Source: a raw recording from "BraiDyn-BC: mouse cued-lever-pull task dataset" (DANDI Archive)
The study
Water-restricted, head-fixed mice learned over 15 sessions to pull a lever with the right forelimb within 1 s of a tone and hold it for a water drop, while the dorsal cortex was imaged through the intact skull.

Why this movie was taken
It is one of many sessions collected to link cortical activity to behaviour during learning; nobody chose it for what it shows. Female VG1-GC#54 (VGluT1-Cre::Ai162, 123 days), awake, training day 11. GCaMP6s in excitatory neurons reports population calcium, not single cells. Olfactory bulbs at top, visual cortex at bottom, left hemisphere on the left. Left panel: blue-excited fluorescence, fixed contrast. Right panel: blue minus violet dF/F against each pixel's 25th percentile in the clip, black -5.4% to white +22.8%; some blood-flow signal may remain on vessels. Nine raw frames averaged per frame, about 0.3 s; excerpt 0-59.4 s; no spatial scale. Tones (0.2 s) at 3.9, 11.6, 40.0 s, each followed by a successful pull; water at 4.5, 12.0, 40.3 s. Long pulls: 4.3-6.8, 11.9-15.5, 20.7-24.4, 40.1-42.9 s; others, mostly brief, occur outside cued trials. Licks include 4.6-5.1, 12.0-12.8, 20.5-21.2, 34.4-35.0, 40.4-41.3 s.

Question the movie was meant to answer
Does cortical activity change around tones, pulls, licks and water, and if so where and when, and what happens between them?

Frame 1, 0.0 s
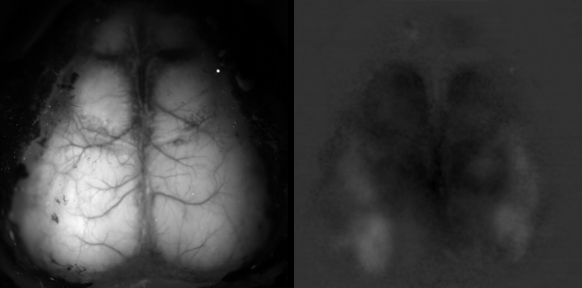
The dorsal cortex of this awake mouse is a sheet of interconnected areas seen through intact skull: frontal and motor cortex behind the olfactory bulbs, somatosensory cortex further back and to the side, retrosplenial cortex along the midline, and visual cortex at the rear. VGluT1-Cre restricts GCaMP6s to excitatory neurons; when they spike, calcium enters and the indicator brightens, then fades over about a second, so each patch sums many cell bodies and their neuropil. The surface vessels absorb light and stand out dark in the raw fluorescence. In this task, sound should reach motor circuits that drive the right forelimb, mainly through left motor cortex, while paw, tongue and water feedback return to sensory areas. The recording tests whether those steps appear as local or cortex-wide activity.

Now, almost 4 s before the first tone, the cortex is mostly quiet but not uniform. Frontal, motor and midline areas sit slightly below their own low-percentile baseline, whereas visual cortex is modestly active on both sides, more strongly on the left, with weaker activity along the lateral margins. With no cue yet, this is probably spontaneous activity, or perhaps visual input or a whisker or body movement; one frame cannot distinguish them.

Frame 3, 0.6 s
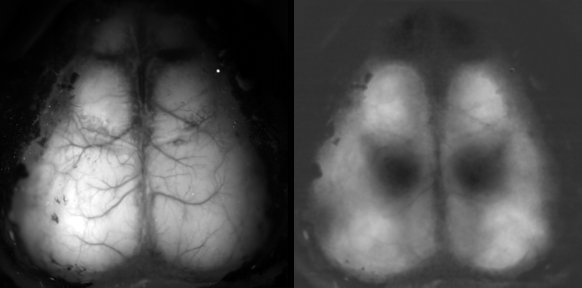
Excitatory neurons across much of the dorsal cortex have become active, in a back-to-front order and nearly symmetrically in the two hemispheres. Visual cortex rises first and strongly on both sides, with weaker activity in retrosplenial and midline cortex; within about 0.3 s frontal-motor and lateral sensory cortex brighten too, while visual cortex is already fading. The weak visual activity noted earlier was therefore probably the start of this event.

One paired region does not join: a patch on each side of the midline, probably hindlimb and trunk somatosensory cortex, remains near or slightly below baseline. That could mean missing input or active suppression, which this signal cannot separate.

No tone has sounded, and no long pull or listed lick coincides. Long-range corticocortical and callosal connections, shared thalamic drive or an arousal change could coordinate such an event; an unlisted movement remains possible. Sampling at 0.3 s cannot distinguish a travelling wave from areas activating in sequence.

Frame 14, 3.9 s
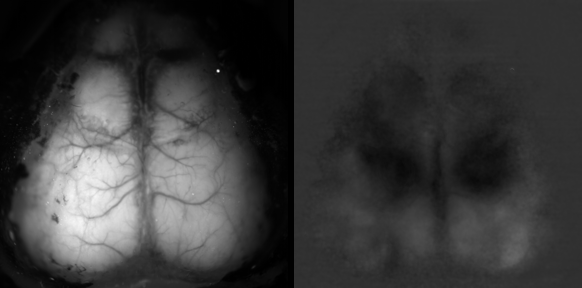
The first event ends quickly: by 1.2 s most excitatory populations are back near baseline. That is fast for GCaMP6s, so spiking probably stopped abruptly, though imperfect blood-flow correction could sharpen the drop.

A second spontaneous event then recruits a different set of areas. Retrosplenial, midline and medial frontal cortex activate together with parietal, lateral and visual association areas by 1.8 s and peak near 2.4 s. Anterolateral frontal and sensory cortex, strong in the first event, now stays low, as does part of left visual cortex. The front fades before the back. Midline-parietal coactivation resembles the default-mode-like network described in other mouse work, in which retrosplenial cortex is a hub [PMC11116703].

The paired somatosensory patch is lowest as the first event ends, stays below baseline through this one, nears it at 3.3 s and drops again by 3.9 s, so it is not simply inert; competing inhibition is one guess.

At tone onset the cortex is again quiet, with only weak visual and retrosplenial activity, visual more on the right, and no clear tone response yet. No pull or lick is recorded before the tone and body movement is well below the session average, so lever movement did not drive either event; subtle facial movement remains possible.

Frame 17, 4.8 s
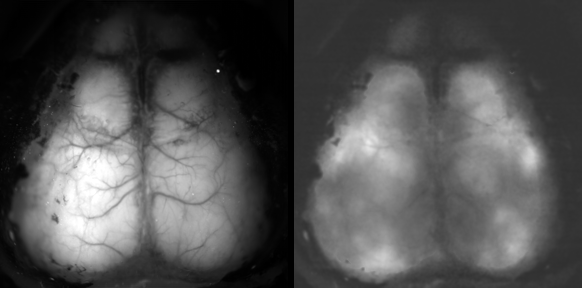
The trial turns the quiet cortex into a broad sensorimotor response within a second of the tone. At 4.2 s, around the start of the pull, excitatory activity rises only slightly, and the previously low somatosensory patches begin to recover. Activity then climbs by 4.5 s and is strong at 4.8 s, during water and licking, in frontal-motor, lateral sensory and posterior visual areas, while midline and retrosplenial cortex stay lower. This is a different pattern from the midline-parietal event before the tone.

Left sensorimotor cortex carries a broad, strong patch reaching toward the midline, as expected for right-forelimb commands and paw feedback. Right frontal cortex and a compact right lateral area are also active; licking and orofacial input probably contribute, but pull, water and lick signals overlap here.

The brief midline brightening at 4.2-4.5 s follows the sagittal sinus and its tributaries, so it is probably uncorrected blood signal or brain motion, not neuronal firing.

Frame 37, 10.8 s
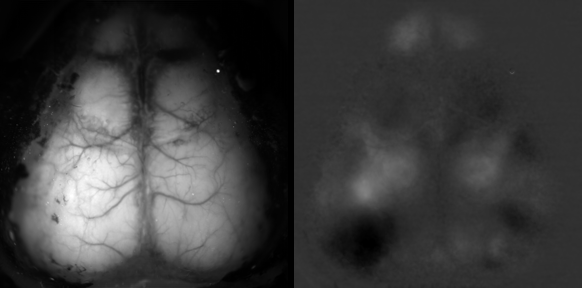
Excitatory activity moves from the broad sensorimotor-visual response into the paired patches on either side of the midline, probably hindlimb and trunk somatosensory cortex, which had sat out the spontaneous events. They strengthen through the lever hold, keep building after release at 6.8 s and peak near 8.7 s, about 22% above baseline on the left and 15% on the right, while frontal and visual activity declines. Licking has dwindled to single contacts at 6.2 and 7.1 s, so several seconds of growth cannot be lingering indicator from the reward response, and spiking must continue. Recorded body movement runs at more than three times the session average at 6-8 s, just before the peak, so paw and postural feedback is a plausible drive. The left patch is stronger and spreads posterolaterally, whereas cortex just lateral to it stays weaker, so this is not uniform arousal.

Frontal cortex is near baseline by 9.9 s, and by 10.8 s the patches have fallen to about a quarter of their peak but remain active. Left visual cortex then drops well below baseline, with a smaller dip on the right, suggesting reduced firing, though delayed blood-volume change could contribute. The olfactory bulbs remain weakly bright, perhaps from sniffing. The next tone is still 0.8 s away, so most of the cortex has quietened without a cue.

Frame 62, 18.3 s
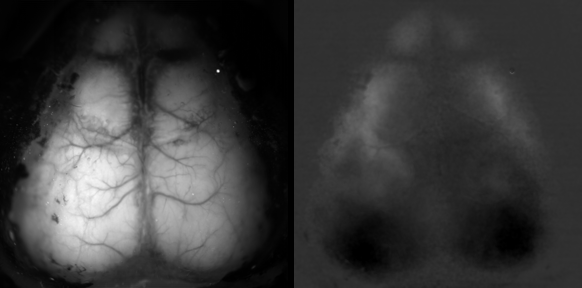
The second trial again recruits broad sensorimotor and visual activity, but posterior visual cortex is already active around the tone, mainly on the right at 11.4-11.7 s, so the visual part cannot be credited to the trial alone. The broad rise is under way at 12.0 s, 0.4 s after the tone as pull, water and licking begin together, and is near its peak by 12.6 s. Frontal-motor, lateral sensory and posterior visual cortex brighten in both hemispheres while midline and retrosplenial cortex stay lower, so the first trial's pattern recurs. It is still strong at 13.2 s, after licking stops, with left sensorimotor and left posterior visual populations prominent; GCaMP6s decay, ongoing spiking and the raised body movement recorded at 12-14 s could all contribute.

Activity starts to fall by 14.4 s although the lever is held until 15.5 s, so holding alone does not sustain it. The paired somatosensory patches decline too, making the hold an unlikely sole cause of their earlier long rise.

An uncued pull at 16.7-17.6 s, with one lick contact at 16.8 s, brings back a weaker anterolateral and frontal response on both sides, peaking near 17.7 s, as expected for forelimb and orofacial movement. It is fading but still present at 18.3 s, when visual cortex has dropped below baseline on both sides after weak posterior activity near 17.4 s. Firing there probably fell, though delayed blood-volume change remains possible.

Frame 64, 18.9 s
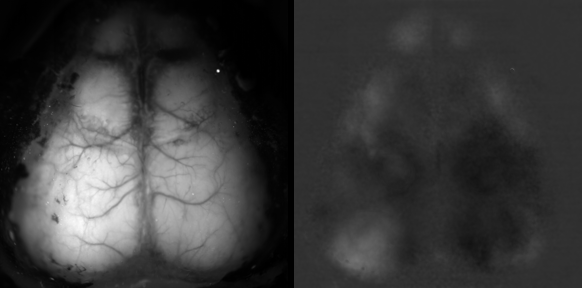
Excitatory neurons in left visual cortex switch from their low state to clear activity within about 0.3 s. At 18.6 s the dip is still deepening on the right, while on the left its posterior core is just starting to lift; by 18.9 s left visual cortex is above baseline. So quick a reversal favours renewed, synchronised spiking over a slow blood-volume recovery. Right visual cortex lags, still below baseline apart from a weakly active posterolateral rim, so any shared drive reaches the hemispheres unequally. Input to the right eye or a local spontaneous upswing could explain the bias.

Meanwhile activity fades in anterolateral frontal-sensory cortex, and parietal and somatosensory cortex sink below baseline, more widely on the right. The cortex is therefore redistributing activity rather than rising as a whole. No tone sounds, but a brief lever pull begins at 19.0 s with a lick contact at 19.1 s, within about 0.1-0.2 s of this moment. At this sampling the visual onset cannot be placed clearly before or after that small movement. The left-biased visual onset resembles the start of the first event, but whether it will spread is not yet clear.

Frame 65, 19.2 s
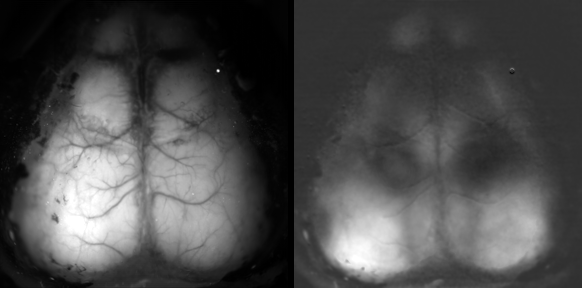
Excitatory neurons in visual cortex now surge on both sides, so the left-biased onset has become a bilateral event. Right visual cortex jumps from below baseline to strong activity within one 0.3 s step, while the left, which started earlier, remains stronger. Callosal input from the left could recruit the right, but shared thalamic or arousal drive with unequal onset would look the same.

Retrosplenial cortex and a medial strip further forward also rise, more weakly. The paired somatosensory patches again stay out: the right remains clearly below baseline at its lateral core, and the left is low with a slightly higher core. Most of frontal cortex has barely changed. This matches the early, posterior stage of the first event.

No tone sounds, but a brief lever pull (19.0-19.3 s) and a lick contact (19.1 s) coincide, so movement, the arousal around it, or its visual consequences could drive or amplify the surge. The first event arose without any recorded pull, so a pull is not required. Fine edges along the vessels suggest a slight brain shift, consistent with movement, but such a shift could not produce the broad visual rise.

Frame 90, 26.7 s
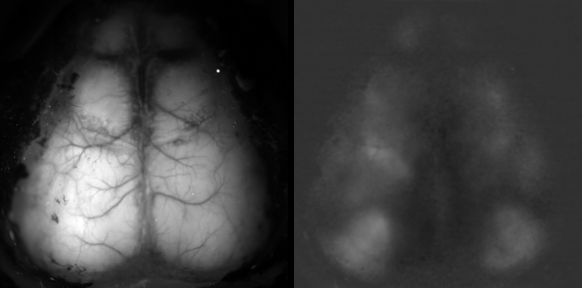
The uncued pull (20.7-24.4 s) and its licking at first engage mainly sensorimotor cortex, without the broad visual activation seen in both rewarded trials. The posterior surge is over by 20.4 s, with right visual cortex well below baseline. By 21.6 s, during the hold and just after licking, excitatory neurons are active along the anterolateral frontal-sensory margins of both hemispheres, a likely orofacial contribution, and in a left somatosensory patch much stronger than its right partner, as expected for right-paw feedback and motor output. Visual cortex stays near baseline and drops deeply on both sides at 22.5 s, so pulling and licking alone need not drive it; water, the tone or arousal may add that component, and recorded body movement is lower here than in the two trials.

The left patch shrinks during the hold to a narrow oblique band. Left visual cortex then becomes strongly active almost alone from 23.4 to 24.9 s, starting a second before lever release, which suggests a local upswing or one-sided visual input rather than a release signal. Most areas are low by 25.5 s, especially right somatosensory cortex. Both visual areas recover at 25.8 s, before a brief pull and lick contact at 26.2-26.5 s, whereas the left band recovers only once that pull has begun, fitting right-forelimb feedback.

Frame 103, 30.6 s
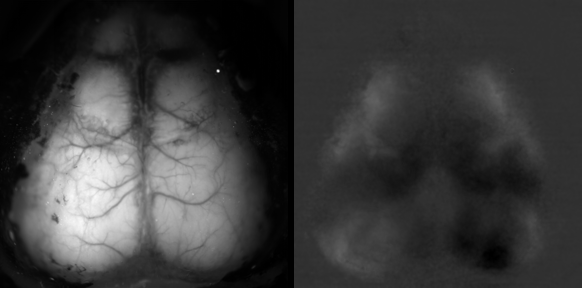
Excitatory neurons in visual cortex produce a third uncued posterior event. A brief pull and lick contact at 27.0-27.1 s accompany a stronger left somatosensory band, as expected for right-forelimb movement, while right visual cortex fades. From 27.6 s both visual areas surge, the left more so, peaking at 27.9 s with weaker retrosplenial and medial activity and low right and falling left somatosensory patches. This repeats the 19.2 s pattern, which also came with a brief pull and lick, so it is either a recurring network state or a response that follows small movements. Sharp vessel edges suggest a slight brain shift, which fits movement.

The surge is gone by 28.8 s, leaving both somatosensory patches well below baseline. Another pull (29.0-29.7 s, lick contact at 29.0 s) then brings bilateral anterolateral frontal-sensory activity, strongest at 29.4-29.7 s, with a brief visual rise. Forelimb and orofacial movement explain this better than a delayed forward spread of the surge.

Right visual cortex falls from modest activity at 29.4 s to a deep low at 30.0 s, and the left follows by 30.3 s before lifting again by 30.6 s. Such fast drops favour reduced firing, although blood volume may contribute.

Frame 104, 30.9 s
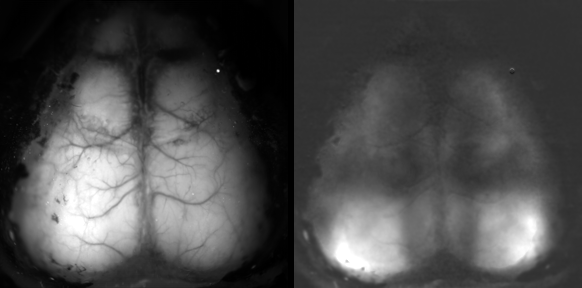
Excitatory neurons across both visual cortices fire together in a fourth uncued posterior event, about 3 s after the last. Within one 0.3 s step, right visual cortex goes from its low to strong activity and left visual cortex from weak to strong, brightest posterolaterally. As at 18.9 s, left visual cortex had lifted one frame earlier while the right was still low, so callosal recruitment remains possible alongside a shared thalamic or arousal drive with unequal onset.

The rise stops abruptly at the medial edge of visual cortex. Retrosplenial cortex brightens much less, and the somatosensory patches recover only slightly, so recruitment follows area borders. Anterolateral activity changes little, apart from a small right sensory patch.

A brief pull and lick contact at 30.5-30.6 s come just before this surge, and faint vessel edges again suggest slight brain movement, so a small movement may trigger or accompany it. Visual cortex was also low before the 18.9 s surge, at first on both sides; rebound from reduced firing is another guess.

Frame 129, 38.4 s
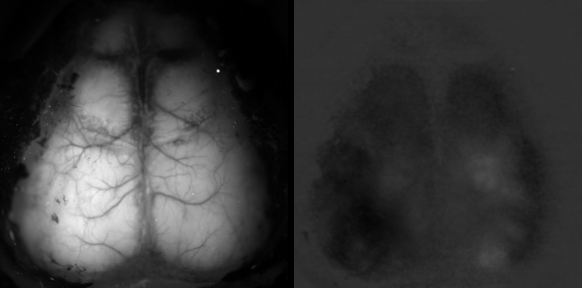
An uncued pull (34.1-35.3 s) with licking (34.4-35.0 s), but no tone or water, now recruits the broad sensorimotor-visual pattern of the rewarded trials. The posterior surge is over by 32.1 s, when the paired somatosensory patches activate while visual cortex falls. By 33.3 s visual cortex is deeply below baseline, more extensively on the left; reduced firing, or delayed blood volume after so strong a surge, could explain this.

Frontal-motor and sensorimotor neurons are already active at 34.2 s, with the pull and before the first listed lick. By 34.8 s excitatory neurons in frontal-motor, lateral sensory and visual cortex are active on both sides, with midline cortex lower. Neither water nor tone is therefore needed for the visual component. Recorded body movement at 34-36 s matches the first two rewarded trials and exceeds that of the uncued pull near 21 s, so movement or the arousal around it is likelier.

After licking, activity withdraws into the somatosensory patches by 37.2 s and has largely faded by 38.4 s, leaving left visual and lateral cortex low. This repeats the first trial's sequence after a much shorter hold. The right patch is now stronger, arguing against right-paw feedback as sole driver; postural movement is a guess. The olfactory bulbs brighten transiently, perhaps with sniffing.

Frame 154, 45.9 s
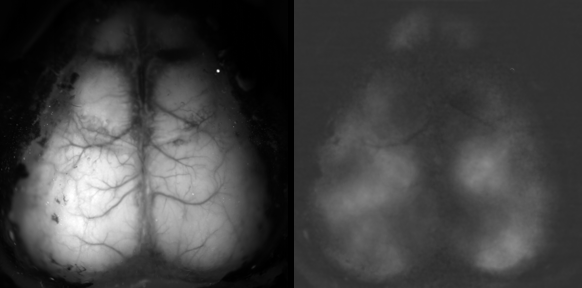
The third rewarded trial repeats the first trial's sequence: excitatory activity spreads broadly, then withdraws into the paired somatosensory patches. At 39.6 s, before the tone, left visual cortex is already active posteriorly, with weaker retrosplenial and midline activity, while the patches and anterolateral cortex are low. Visual activity at 40.8 s therefore cannot be credited to the trial alone. By then, during pull and licking, midline dominance has given way to bilateral frontal-motor, lateral sensory and visual activity.

During the hold at 42.0 s, after the main licking bout, left sensorimotor cortex is strongest, consistent with right-forelimb output and feedback. Both patches stay strong after release at 42.9 s, through a second pull at 43.3-44.1 s, so their persistence cannot be separated from further lever movement. By 44.7 s the right matches or exceeds the left, which right-forelimb signals alone would not predict; bilateral postural input is a guess. The sinus-shaped brightening at 42.0-43.5 s is probably vascular or motion signal.

By 45.9 s the patches weaken and visual cortex recovers, now more on the right, so its left bias is not fixed. The olfactory bulbs, low before the tone, stay bright from about 43 s, perhaps with sniffing.

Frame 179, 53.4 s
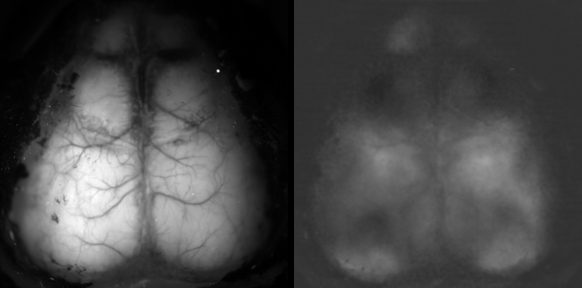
Excitatory activity moves in turn through visual cortex, the midline-retrosplenial areas and the paired somatosensory patches, and each swing into the patches now comes with a lever pull. Right visual cortex is active near 46.5 s while the left is below baseline. After the patches fade, somatosensory cortex dips by 48.3 s while weak retrosplenial activity builds. A pull at 49.0-49.4 s is followed by strong patches at 49.8 s, with lateral sensory and posterior visual cortex, more extensive on the right; the left patch and most other areas are low by 51.0 s.

At 52.2-52.5 s retrosplenial and medial frontal cortex peak as two strips flanking the darker sinus, which favours neural activity over a sinus signal, while anterolateral sensory cortex is low. By 53.4 s this has reversed: the patches and posterior visual cortex are active and the midline is weaker, after a pull at 52.8-53.4 s. The earlier midline-parietal event showed the same opposition.

No tone or lick coincides, so forelimb and postural feedback probably drives the patch phases, while the midline phases begin before the pulls and look internal. A role in preparing movement, or mutual inhibition with the patches, is a guess. The olfactory bulbs, bright until about 50 s, drop below baseline with the midline peak, then partly recover; sniffing or arousal could change in step, but breathing is not recorded.

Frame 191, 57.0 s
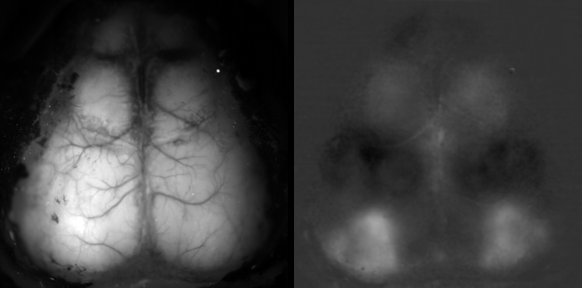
Excitatory activity shifts into widespread rises and falls, with a different set of areas recruited each time. The paired somatosensory patches shrink toward compact cores by 54.3 s, then most of the dorsal cortex drops below baseline at 54.6 s, deepest in visual cortex. Left visual cortex rises first at 54.9 s while the right is still low, and by 55.2 s medial frontal, retrosplenial, lateral sensory and visual populations are active together while the patches stay low. This fades to a second broad low at 56.4-56.7 s, and by 57.0 s both visual cortices surge, the left more strongly, with modest frontal activity and low somatosensory cortex.

Both upswings follow lows, which fits rebound from reduced firing, though it does not prove it. Such fast swings are unlikely to be purely blood-volume changes. In other mouse work, the two hemispheres are more correlated in quiet wakefulness than during whisking [PMC8253780]. After a brief pull at 53.7 s no pull, lick or tone is recorded, and body movement stays below the session average, so an internal state is likely, though facial movement remains possible.

The olfactory bulbs dip at both upswings and brighten at 56.4 s; a tie to sniffing or arousal is a guess, since breathing is not recorded. The persistent sinus-shaped brightening is probably vascular.

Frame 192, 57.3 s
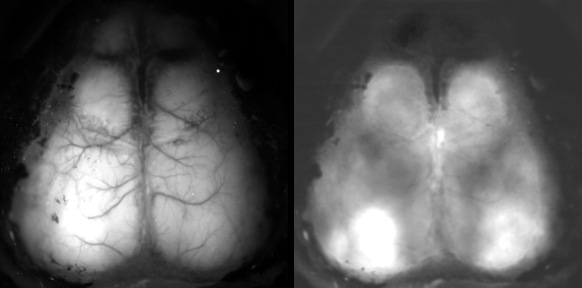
Excitatory neurons across nearly the whole dorsal cortex now join the visual surge, in one 0.3 s step. Visual cortex led at 57.0 s and is still strongest, especially on the left. Frontal-motor, lateral sensory and retrosplenial populations have since risen steeply on both sides, repeating the back-to-front order of the first event. Long-range corticocortical connections could pass the activity forward, but a shared thalamic or arousal drive reaching areas with different delays would look similar.

The paired somatosensory patches swing from below baseline to modestly above it, yet with the cortex just lateral and anterior they remain among the least active areas. Their exclusion from posterior events is therefore relative, not absolute; weaker input or stronger local inhibition is a guess. The olfactory bulbs stay low, the left more so, which argues against a simple brightness change across the whole field.

A lever pull starts at 57.4 s, about when this activation becomes widespread, with no tone or lick. The visual surge came before the pull, so it is not feedback from it, but the frontal-motor and somatosensory rise may include motor command and movement signals as well as a spreading internal event.

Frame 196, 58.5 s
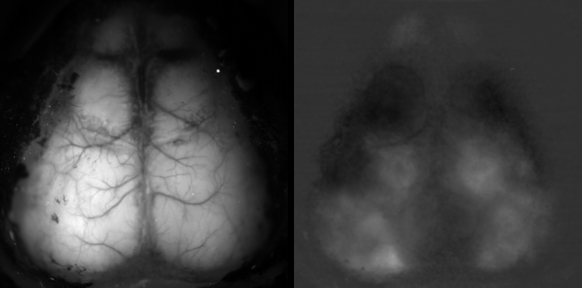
The widespread event collapses from front to back, and the paired somatosensory patches join late instead of fading with it. Frontal-motor activity weakens by 57.6 s, especially on the left, while the patches catch up with their surroundings. They stand out by 57.9 s, and by 58.5 s remain active, the right more strongly, while frontal and anterolateral sensory cortex lie below baseline and retrosplenial cortex is near it. Decay of the same indicator should not reverse this ranking, so excitatory neurons in the patches probably fired later or longer. Their low activity at 57.3 s therefore looks more like delay than exclusion, at least in this event.

Visual cortex declines more slowly, and on the left the strongest activity shifts to its posteromedial edge, so visual subregions do not switch off together. The frontal low probably reflects reduced firing, though delayed blood volume could deepen it. The olfactory bulbs brighten slightly as frontal cortex falls. A lever pull at 57.4-57.7 s ended just before the patches peak at 57.9 s, so paw or postural feedback from it is a likely contributor to their late activity.

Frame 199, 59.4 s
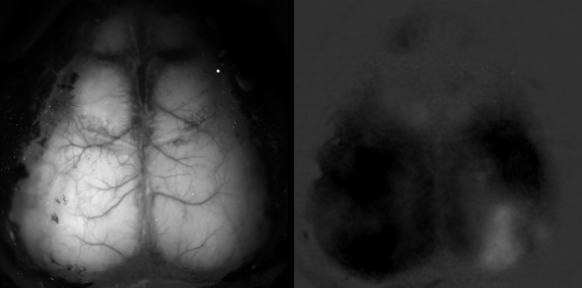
Excitatory activity withdraws from most posterior cortex, and the two visual cortices, which usually surged together, now go opposite ways. At 58.8 s visual activity fades on both sides while the somatosensory patches hold on as compact cores; these collapse over the next 0.6 s. Left visual and somatosensory cortex and right lateral sensory cortex then sink far below baseline. Meanwhile a strip of right visual cortex brightens again by 59.1 s and strengthens by 59.4 s, so its neurons have probably resumed firing rather than just holding residual calcium. Callosal links evidently do not force both sides into the same state; unequal visual input or a local upswing is a guess. Reduced firing probably underlies the lows, perhaps deepened by delayed blood volume.

Frontal cortex recovers to near baseline as the left olfactory bulb dips, another inverse swing. No tone, listed lick or long pull coincides, so the clip ends as it began: cortex reorganising between trials, with task responses superimposed on that ongoing activity.

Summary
Mouse dorsal cortex links visual, somatosensory, retrosplenial and frontal-motor areas through corticocortical, callosal and thalamic connections. GCaMP6s here reports pooled excitatory calcium. Between trials, activity kept reorganising. Posterior surges led by visual cortex occurred at 0.3-0.6, 18.9-19.2, 27.6-27.9, 30.9 and 57.0-57.3 s; the first and last spread to frontal cortex. Midline-retrosplenial activity peaked near 2.4 and 52.5 s. After the tones at 3.9, 11.6 and 40.0 s, frontal-motor, lateral sensory and visual areas became active on both sides during pulling, water and licking (4.8, 12.3, 40.8 s). After the first and third trials, and after an uncued pull with licking at 34.1-35.3 s, activity withdrew into paired medial somatosensory patches, probably hindlimb and trunk. In the first trial these peaked near 8.7 s, after the strongest body movement recorded, and were weaker but still active at 10.8 s. At 59.4 s the clip ended with right visual cortex active and left visual cortex deeply low.

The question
Partly. Cortex changes around every rewarded trial: broad bilateral sensorimotor-visual activity appears within about a second of the tone, but tone, pull, water and licks overlap, and visual cortex was already active before or around the second and third tones (11.4, 39.6 s). An uncued pull with licking favoured left somatosensory and anterolateral cortex, with little visual activity (21.6 s); another, with more body movement, recruited the broad pattern (34.8 s), so neither tone nor water is required. Over the clip, frontal and anterolateral activity tracks recorded body movement closely (correlation about 0.8 in 2 s bins), retrosplenial activity weakly (0.3). Between trials, activity is comparably strong and shifts between areas, and several episodes coincide with brief uncued pulls and single licks (19.0, 27.0, 29.0, 30.5 s) or pulls alone (49.0, 52.8, 57.4 s). Three trials, overlapping movements and 0.3 s sampling prevent firm assignment of causes.

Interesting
First, three of the five visual surges follow low visual activity within about 0.3-0.6 s (18.6-19.2, 30.3-30.9, 56.7-57.3 s), which could be rebound from reduced firing. Three surges also come with or within a second after a brief pull and lick, but those at 0.3 and 57.0 s do not, and the same mouse's later rest recording shows similar surges away from lever pulls and without licks. Movement may trigger them but is not needed. Confidence is moderate for the sequence, low for the mechanism. Electrophysiology with thalamic recording, pupil and face video, plus brief silencing of visual cortex, could test it.

Second, the medial somatosensory patches often stay low during posterior or midline events, yet outlast broad activity after trials and rise with pulls at 49.0, 52.8 and 57.4 s. They may follow posture and forelimb feedback, or be delayed by local inhibition. Confidence is fairly high for the timing, low for the cause. Body video, sensory mapping and interneuron imaging could separate these.

Third, midline-retrosplenial activity builds before the pulls at 40.1, 49.0 and 52.8 s and gives way to the patches once the lever moves. It could reflect preparation or an idle network that movement ends. Confidence is low because few cases were seen and other pulls lack it. Many more uncued pulls, aligned to onset with faster sampling, could test it.

